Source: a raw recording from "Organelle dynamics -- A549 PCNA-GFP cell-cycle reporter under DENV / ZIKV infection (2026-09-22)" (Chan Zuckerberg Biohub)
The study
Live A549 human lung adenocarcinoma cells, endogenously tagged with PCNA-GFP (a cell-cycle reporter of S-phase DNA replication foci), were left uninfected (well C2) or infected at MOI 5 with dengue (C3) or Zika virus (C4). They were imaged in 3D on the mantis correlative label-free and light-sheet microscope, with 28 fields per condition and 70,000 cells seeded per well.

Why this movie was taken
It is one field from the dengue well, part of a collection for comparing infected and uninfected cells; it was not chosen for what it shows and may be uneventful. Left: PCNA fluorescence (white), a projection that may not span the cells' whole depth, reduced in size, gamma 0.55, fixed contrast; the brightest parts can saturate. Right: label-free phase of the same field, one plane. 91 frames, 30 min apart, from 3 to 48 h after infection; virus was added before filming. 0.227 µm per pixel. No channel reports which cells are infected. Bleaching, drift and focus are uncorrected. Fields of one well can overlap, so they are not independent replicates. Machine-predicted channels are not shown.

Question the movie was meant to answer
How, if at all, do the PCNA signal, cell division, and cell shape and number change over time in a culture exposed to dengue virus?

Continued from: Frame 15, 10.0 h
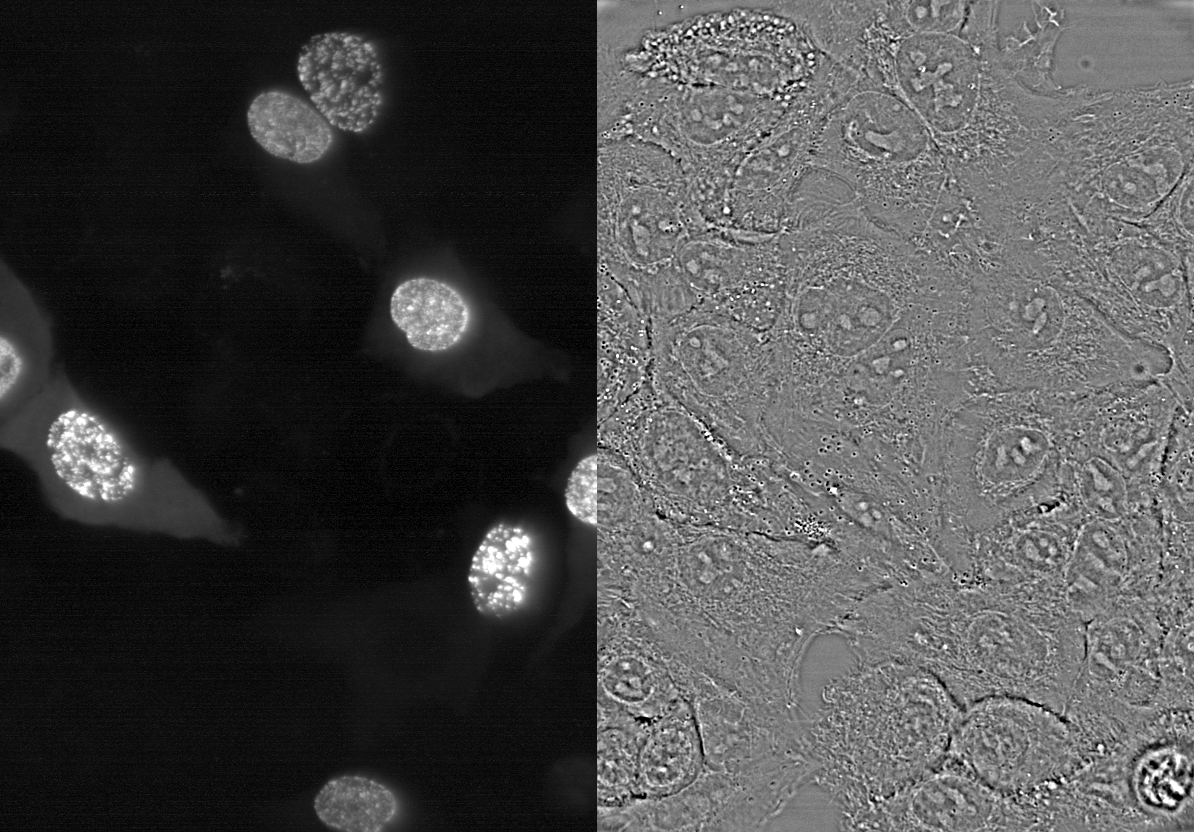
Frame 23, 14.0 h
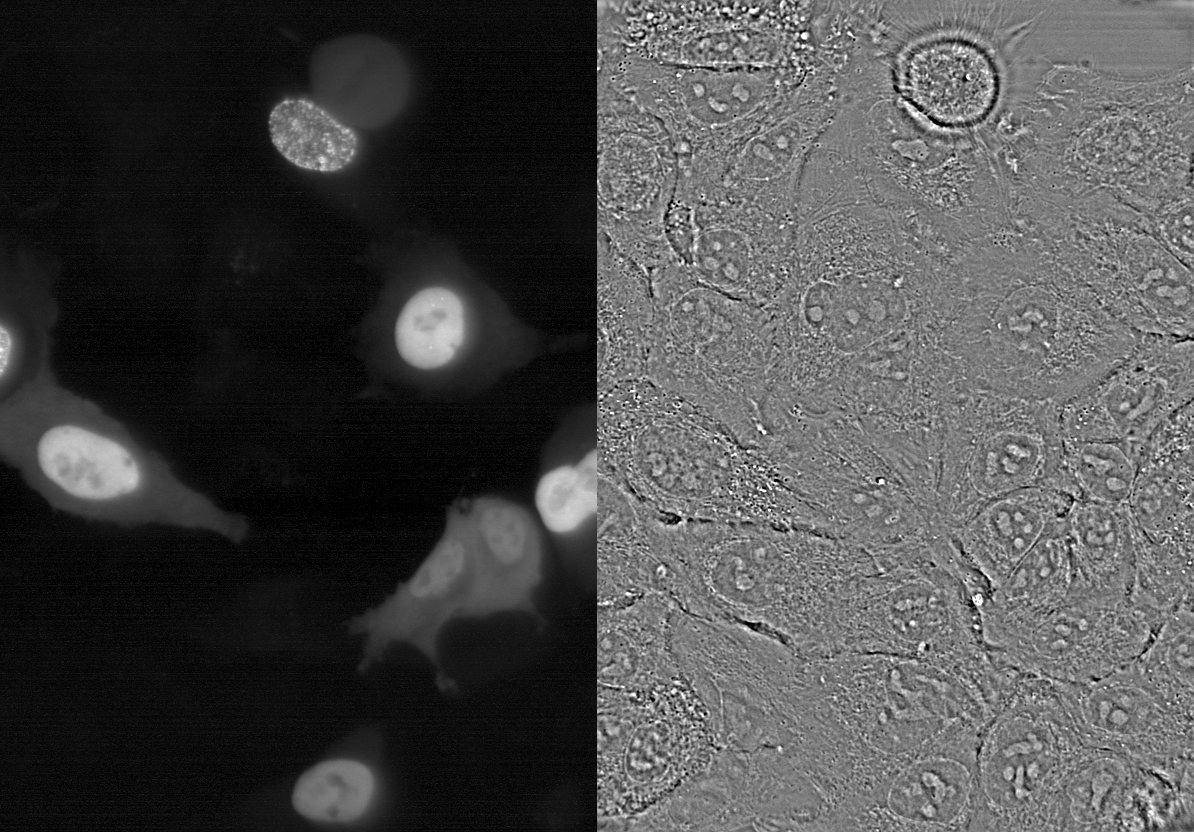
Most of the tagged cells finish replicating, and two go on into mitosis. The elongated nucleus loses nearly all its late-S clusters between 10 and 10.5 h and becomes smooth with nucleolar gaps: clamps are unloaded as the last forks finish, marking G2. By 12.5 h its envelope has broken down, as PCNA fills a rounded cell around a faint dark band, probably the aligned chromosomes. By 13.5 h two daughter nuclei have formed, and by 14 h they spread with ragged margins. Both stay dim, as much PCNA remains in the cytoplasm; whether a membrane fully separates them is unresolved.

The larger top nucleus follows, in G2 by 11.5 h and dispersed in a rounded cell with retraction fibres at 14 h. The left and right-edge nuclei become smooth by 11.5 h; the central and lowest coarsen, then clear by 13.5 h. The smaller top nucleus still replicates.

G2 lasted roughly 2–3 h in the two dividing cells, so neither shows a lasting G2 arrest. Their infection status is unknown.

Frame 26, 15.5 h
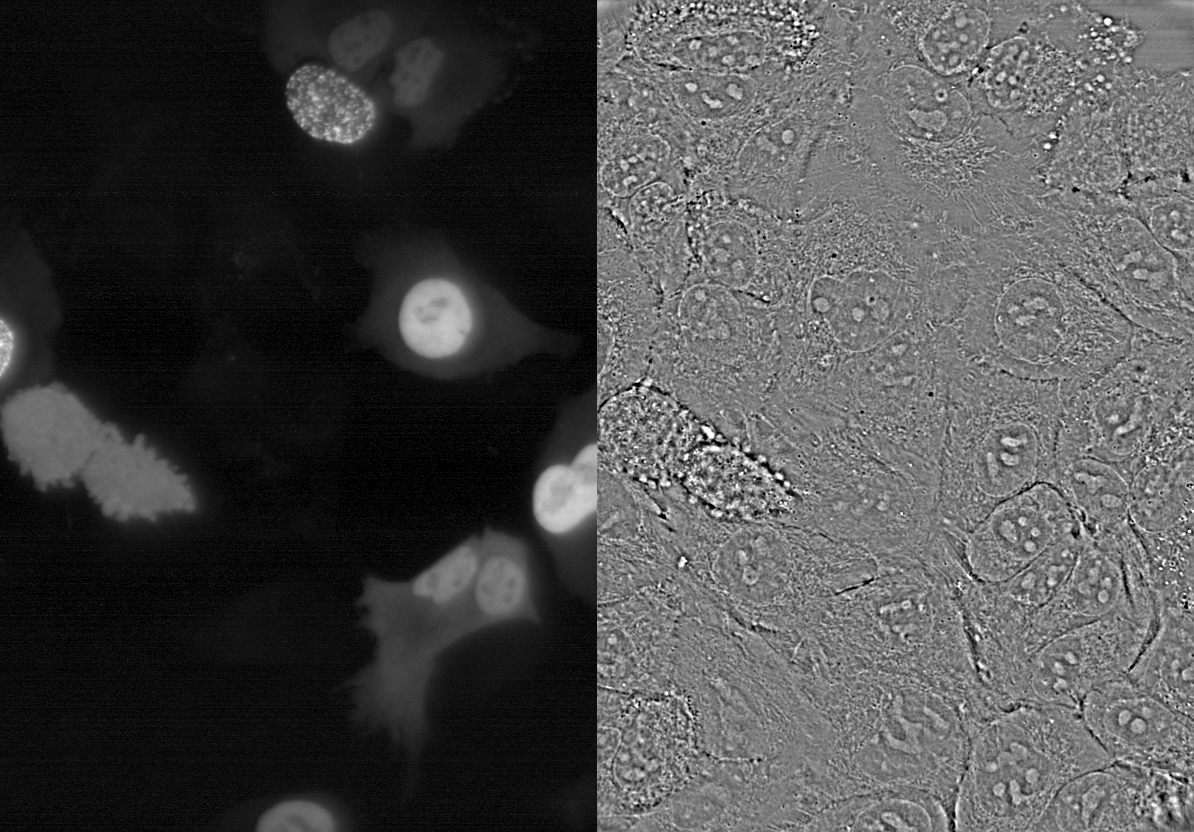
Two more PCNA-tagged cells divide, again soon after replication ends. The left cell, in G2 since about 11.5 h, loses its nuclear boundary by 14.5 h. PCNA then fills the rounded cell except for a dark band, probably the metaphase plate. By 15 h it has become two blebbing daughters, which spread by 15.5 h with PCNA still cytoplasmic, so nuclear import has barely begun. The top cell has split by 14.5 h, and its daughters show distinct nuclei by 15 h. In the first tagged pair, nuclei now stand out more from the cytoplasm, as expected when rebuilt nuclei re-import PCNA in early G1.

Untagged cells divide too: an upper-right cell rounds with a visible chromosome band and respreads by 15.5 h, probably as two daughters.

The central and right-edge nuclei stay smooth, so the right-edge G2 is now at least 4 h, longer than in the others. The smaller top nucleus still replicates, probably after more than 11 h. Neither delay can be assigned to dengue.

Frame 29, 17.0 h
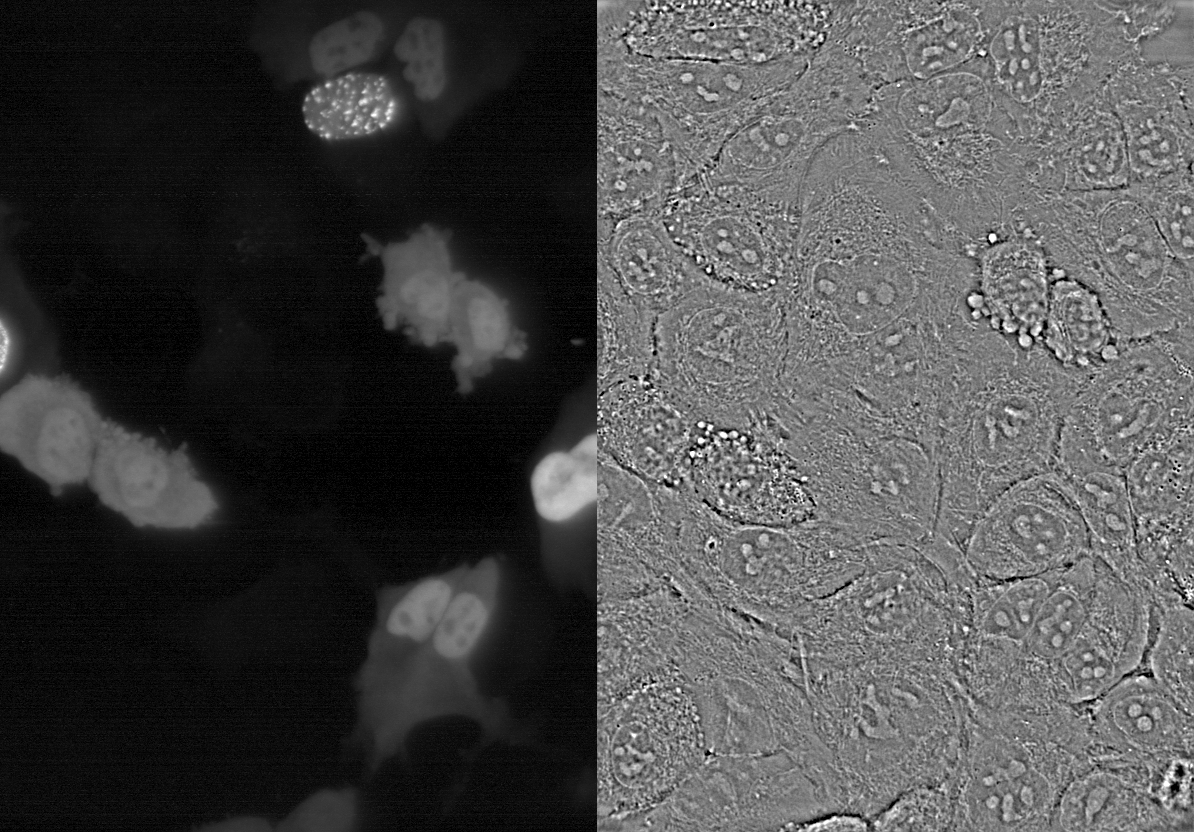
Two more tagged cells pass from G2 through mitosis, each within about an hour. By 16 h the central and lowest cells have lost their nuclear boundaries, and PCNA floods their contracted bodies; retraction fibres mark the central cell's former footprint. Both have split by 16.5 h. At 17 h the central daughters bleb as they respread, with faint nuclei already rising above the cytoplasm, so import is restarting. Since both finished replicating by 13.5 h, their G2 lasted about 2–2.5 h, like their predecessors.

The left daughters also regain nuclear PCNA, and the oldest pair concentrates it further around dark nucleoli, as expected in early G1. That pair's cytoplasm still shows no clear boundary, so incomplete cytokinesis remains possible. In the upper right, paired nuclei support the untagged division.

The smaller top nucleus gathers fewer, larger foci, consistent with late S: replication is slow rather than stalled. The right-edge cell has now stayed undivided in probable G2 for at least 5.5 h, with no assignable viral cause.

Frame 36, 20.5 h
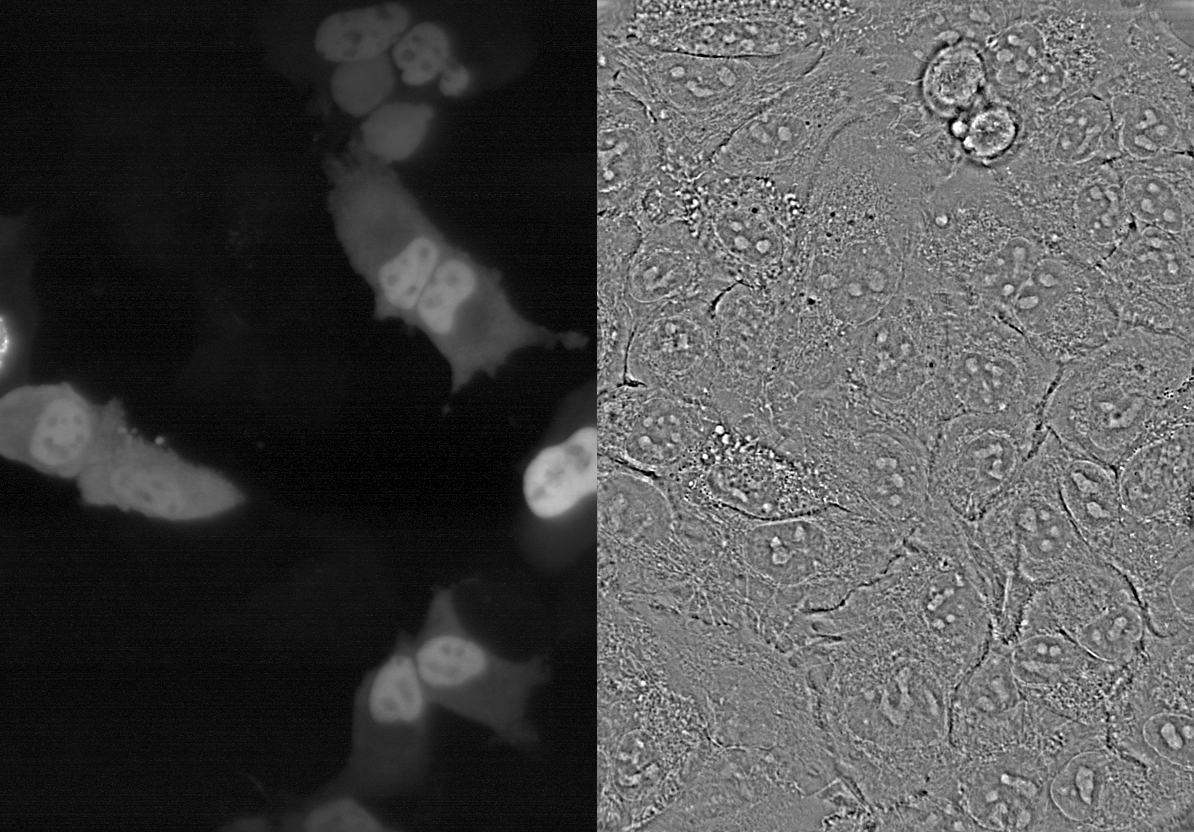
The last replicating nucleus of the top group completes S phase and divides. Its late-S PCNA clusters vanish between 17 and 17.5 h, as clamps unload from finished forks. The nucleus stays smooth through 19.5 h, then PCNA fills a rounded cell at 20 h, and two round daughters with blebs stand apart by 20.5 h. Its S phase lasted about 13.5 h but its G2 only 2–2.5 h, like the others: slow replication did not bring a prolonged G2.

The central daughters rebuild their nuclei as import concentrates PCNA around dark nucleoli by 18–19 h. The oldest pair's bodies now spread apart, making the incomplete cytokinesis considered earlier unlikely. The left sisters differ: one has a distinct nucleus, whereas the other stays granular with much PCNA outside its nucleus, perhaps from slow import or a thicker, stressed cell.

Mitosis is brisk among untagged cells. Three contract around chromosome bands at 18–18.5 h, one near the centre, one toward the left and one at the upper right, and each has probably become a respreading pair by 19–19.5 h. The right-edge cell remains undivided after at least 9 h in apparent G2, now suggesting a pause or arrest, though not necessarily a viral one.

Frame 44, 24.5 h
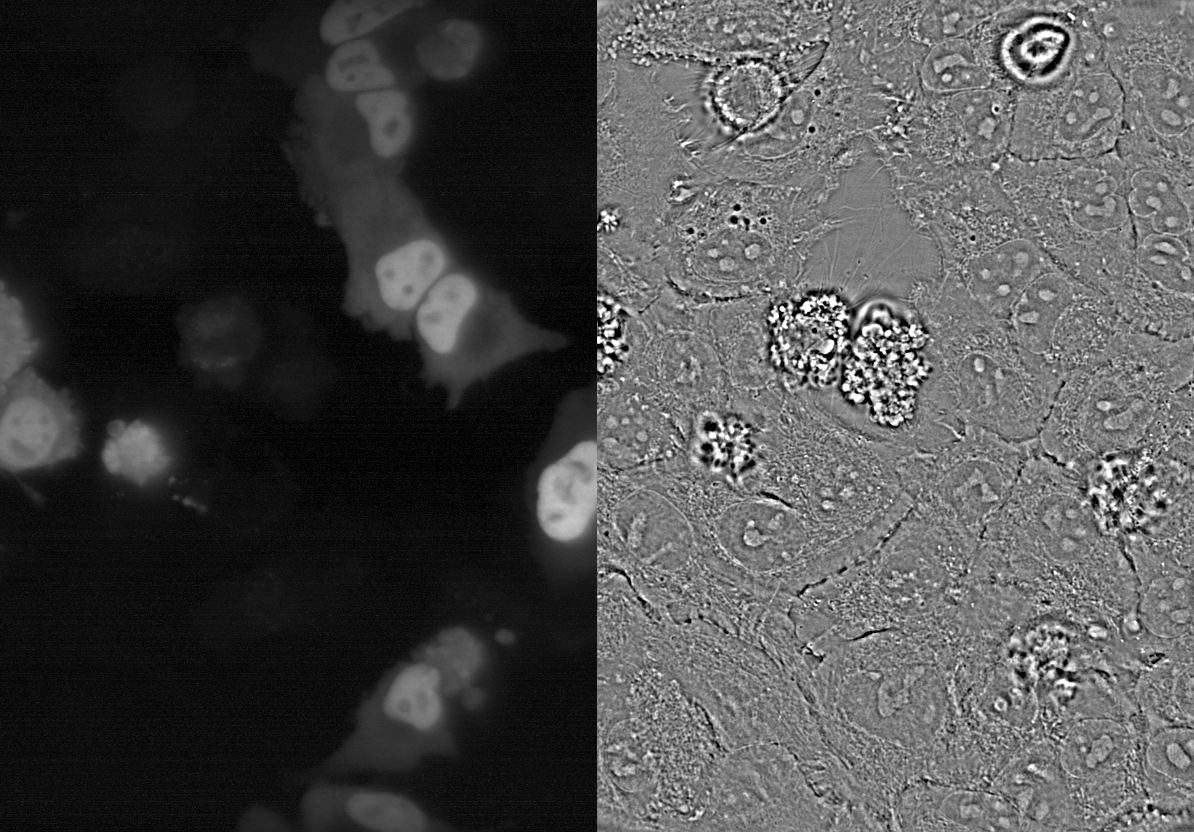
Several cells now die, by a route that looks like apoptosis. Rapid shrinkage into clustered blebs fits caspase-driven actomyosin contraction, though no death marker confirms it. One of the older top daughters, whose nucleus had become lobed with a bud, turns granular by 22 h, and one of the first tagged pair to divide blebs at 22.5 h; both lose nuclear PCNA. The granular left sister keeps its PCNA poorly confined to the nucleus until 23 h, then collapses by 23.5 h, leaving fragments, so stress now explains it better than slow import alone. All three sisters survive, so death is not shared by lineage. Cells with little or no PCNA signal die too: one at the right is blebbed by 22.5 h, and two central neighbours contract together by 24 h, baring substrate. At the left edge, a nucleus that has held S-phase foci since about 8 h apparently ends as a blebbing cell, without reaching G2.

The newest top daughters rebuild nuclei, and an upper cell rounds around a chromosome band, so it is probably in mitosis. The right-edge cell remains undivided after about 13 h.

The onset at 22–24 h is compatible with dengue replication damaging cells. Uninfected fields filmed on the same schedule show almost no such bodies at these hours, which weakens imaging stress as the sole cause, but infection status is unknown.

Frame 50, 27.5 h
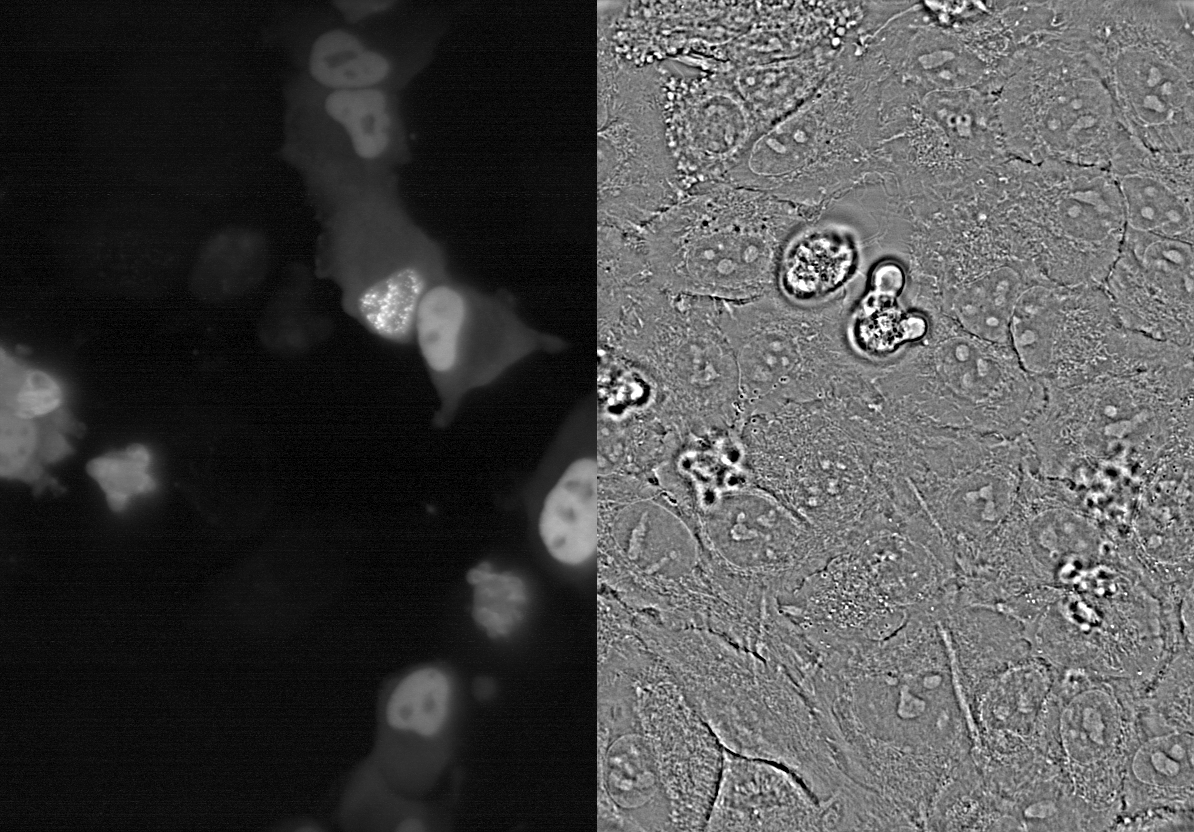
A new replication cycle starts in one tagged daughter of the central pair. Its PCNA stays smooth through 27 h and breaks into many fine, bright foci by 27.5 h, as clamps load at newly fired origins. The pair was born at 16.5 h, so G1 lasted roughly 11 h. Its sister stays smooth, so shared birth has not kept them synchronous.

Death spreads as well. The surviving older top daughter still has an intact nucleus at 25 h; by 25.5 h it has crumpled into bright fragments and by 26 h it is blebbed, so both cells of that pair are lost about 3 h apart. The dying cells contract further without yet disintegrating. The collapsed left sister rounds smoothly at 25.5–26 h, then blebs again, retaining bright PCNA throughout, so its membrane is probably largely intact. The dying lower daughter separates from its sister and fragments into lobes, while the two central cells shrink into dense bodies. Neighbours spread into the space they exposed, maintaining the sheet.

Division continues alongside. The upper untagged cell that rounded around a chromosome band at 24.5 h is two blebbing daughters by 25 h, and both have respread with visible nuclei by 26.5–27 h. The right-edge cell remains undivided after about 16 h. Death and cycling coexist, but infection status remains unknown.

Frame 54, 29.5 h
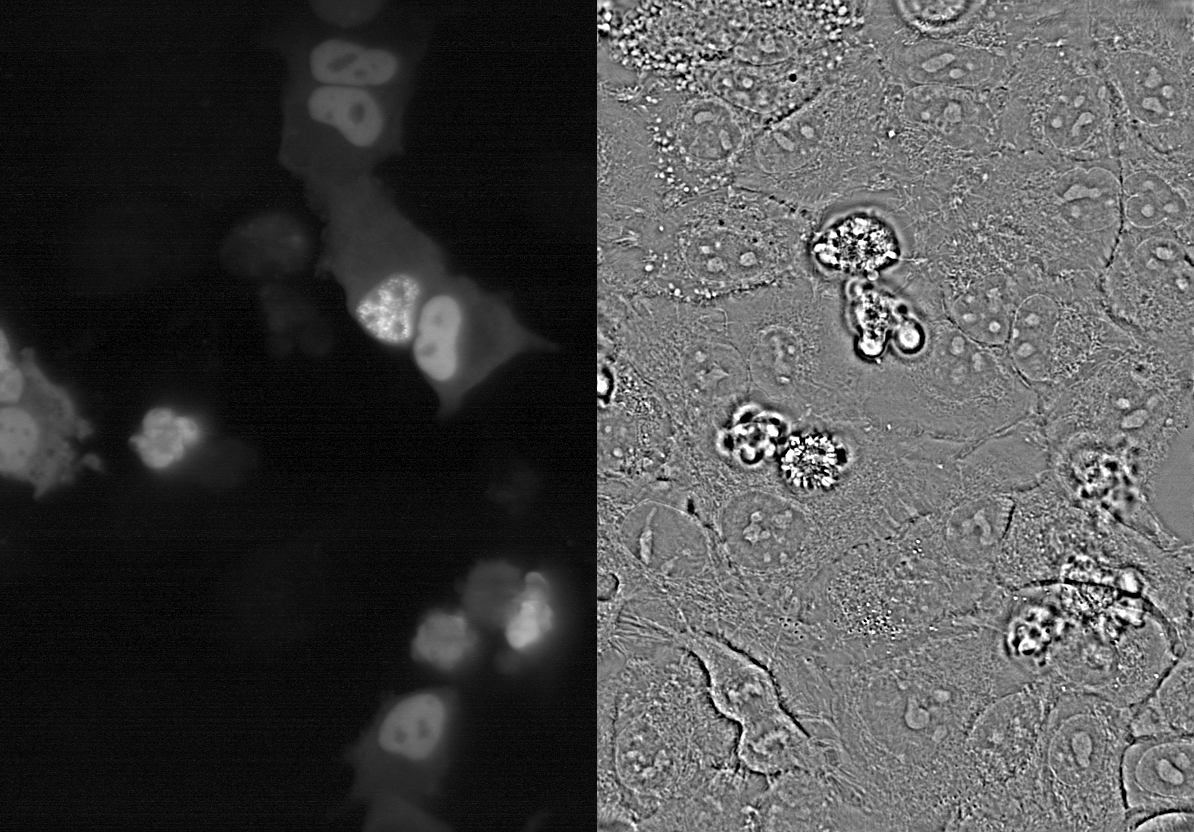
The long-paused right-edge cell now appears to die instead of dividing. Its nucleus keeps bright, smooth PCNA with nucleolar gaps through 29 h, nearly 18 h into apparent G2. By 29.5 h that nucleus is gone: bared substrate lies near its former position, and a compact, lobed body with comparably bright PCNA sits beside the dying lower daughter. The irregular blebbed form favours apoptotic contraction over mitotic rounding, although brief failed mitosis could be missed between frames. A dimmer round body beside it may be a large bleb or another cell.

A central cell with barely detectable PCNA also collapses. Still flat at 28.5 h, it is blebbed and tethered by retraction fibres at 29 h and denser by 29.5 h. In the lower-left island, by contrast, a cell without evident PCNA signal is pinched at 29.5 h into two lobes joined by a waist, each with a chromatin-like patch, so it is probably completing division.

The replicating central daughter keeps its foci while its sister stays smooth, so S phase continues amid the deaths. A prolonged G2 ending in death is compatible with viral or replication stress, but infection status is unknown.

